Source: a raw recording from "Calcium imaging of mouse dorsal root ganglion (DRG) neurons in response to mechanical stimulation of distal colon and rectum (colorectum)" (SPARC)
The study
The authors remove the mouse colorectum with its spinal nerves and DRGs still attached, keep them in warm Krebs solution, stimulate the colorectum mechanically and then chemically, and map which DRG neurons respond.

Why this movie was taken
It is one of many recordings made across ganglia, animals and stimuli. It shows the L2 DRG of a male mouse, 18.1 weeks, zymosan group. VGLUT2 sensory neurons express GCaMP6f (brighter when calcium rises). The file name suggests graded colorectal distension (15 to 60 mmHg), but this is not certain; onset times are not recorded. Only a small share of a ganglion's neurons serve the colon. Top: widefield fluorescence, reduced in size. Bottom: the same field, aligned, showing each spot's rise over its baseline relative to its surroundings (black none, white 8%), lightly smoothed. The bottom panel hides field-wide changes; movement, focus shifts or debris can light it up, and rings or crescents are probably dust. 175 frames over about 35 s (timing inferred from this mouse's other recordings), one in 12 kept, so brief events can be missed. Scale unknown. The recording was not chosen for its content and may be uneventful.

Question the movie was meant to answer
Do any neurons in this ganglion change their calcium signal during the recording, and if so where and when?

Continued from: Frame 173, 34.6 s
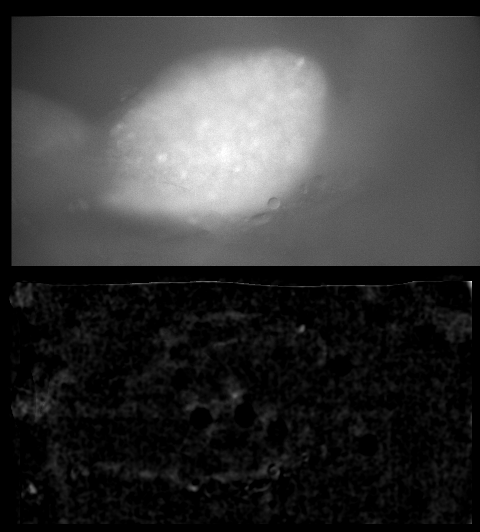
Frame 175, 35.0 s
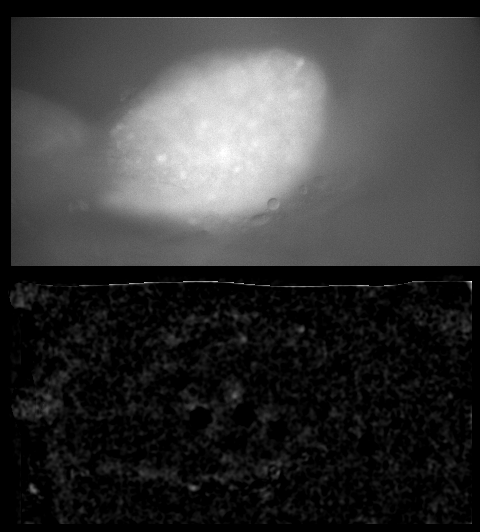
The ganglion ends the recording near rest, with no neuron clearly starting to fire. It barely moves from 34.6 to 35.0 s, still displaced by about a tenth of its length from where it began, and no fifth pull has come.

The central point stays faint beside its dark neighbours and no longer changes. It has fallen to, or slightly below, the level of the patch before the point sharpened near 31 s, as expected once the neuron has cleared its small calcium load. What remains is probably a lasting offset in position or focus rather than calcium.

A faint speck in the upper-central ganglion appears only at 35.0 s, when grain rises across the whole field, probably because smoothing has fewer frames at the end. It cannot be called an onset.

The lower-central and upper-right neurons remain dark. Their brief, separate transients are still the best evidence of activity here, and both had cleared their calcium well before the end.

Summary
Sensory neurons in the L2 ganglion report spikes as soma calcium, which enters through voltage-gated channels and is then cleared by pumps, exchangers and stores. Most VGLUT2 neurons stayed near baseline. A small upper-right neuron gave weak repeated transients from 0 to 5 s, then the strongest signal, rising between 11.7 and 12.3 s, high to about 13.9 s, with a smaller second rise near 15.9 s and recovery by about 18.7 s. A lower-central neuron rose from about 5.0 s and recovered by 8.0 s. Around it, from about 3 to 10 s, lower-margin, upper-central, right-central and upper-middle somata made weaker, separately timed rises. A central one probably followed at 31 to 34 s.

The whole ganglion was also pulled four times, from about 5.8, 12.5, 18.7 and 25.1 s, and recoiled near 10.5, 16.9, 23.5 and 30.0 s. Bands along its edges and several central patches followed this movement rather than calcium. Both clear responders were dark at 35.0 s.

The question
Yes, several neurons changed their calcium. Two are convincing: the lower-central cell (5.0 to 8.0 s, clearest at 5.6 to 6.6 s) and the upper-right cell (0 to 5 s weakly, then 11.7 to 18.7 s, clearest at 12.3 to 13.9 s). Both were compact and stood out in raw fluorescence; the 13.3 s frame shows the second, absent at 21.3 s. Probable ones are the upper-middle cell (falling from 2 s, with a small second rise near 6.4 s), lower margin (3 to 9 s), right-central (5.4 to 9 s), upper-central (4 to 10 s, again near 11 and 20 to 24.7 s) and central (31 to 34 s). Weak responses could be hidden by movement, especially near the upper margin at 25.9 s. The pulls probably mark distension steps, but no neuron followed all of them and some fired before the first, so none can be assigned to the colon.

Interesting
1. The pulls grew, displacing the ganglion by about 8, 19, 23 and 39% of its length. Two repeat recordings of this ganglion show four pulls on nearly the same timetable, a fluid-flow recording shows none, and a published version of the preparation uses four 5 s pressure steps (PMC6513768). Distension is therefore the likely cause, but the fourth pull was not the largest in the repeats, so displacement is not a simple pressure gauge. Test: record pressure, and repeat with the nerve mechanically isolated.

2. Both clear rises began within about a second before the ganglion moved, when pressure may already have been rising, and neither neuron responded to the later, larger pulls. Low-threshold afferents that then desensitise could do this. However, the upper-right cell had already fired while the tissue was still, and neurons are active at scattered times in the fluid-flow recording too, so ongoing firing is at least as likely. Test: repeat identical distensions in varied order, with sham trials.

3. At least four somata besides the lower-central one brightened between about 3 and 9 s, some before the first pull, and far fewer did later. Chance clustering, an unrecorded disturbance before the first step, or activity that wanes with repeated stimulation could explain it; confidence is low. Test: record a long baseline without stimulation and count transients per neuron.

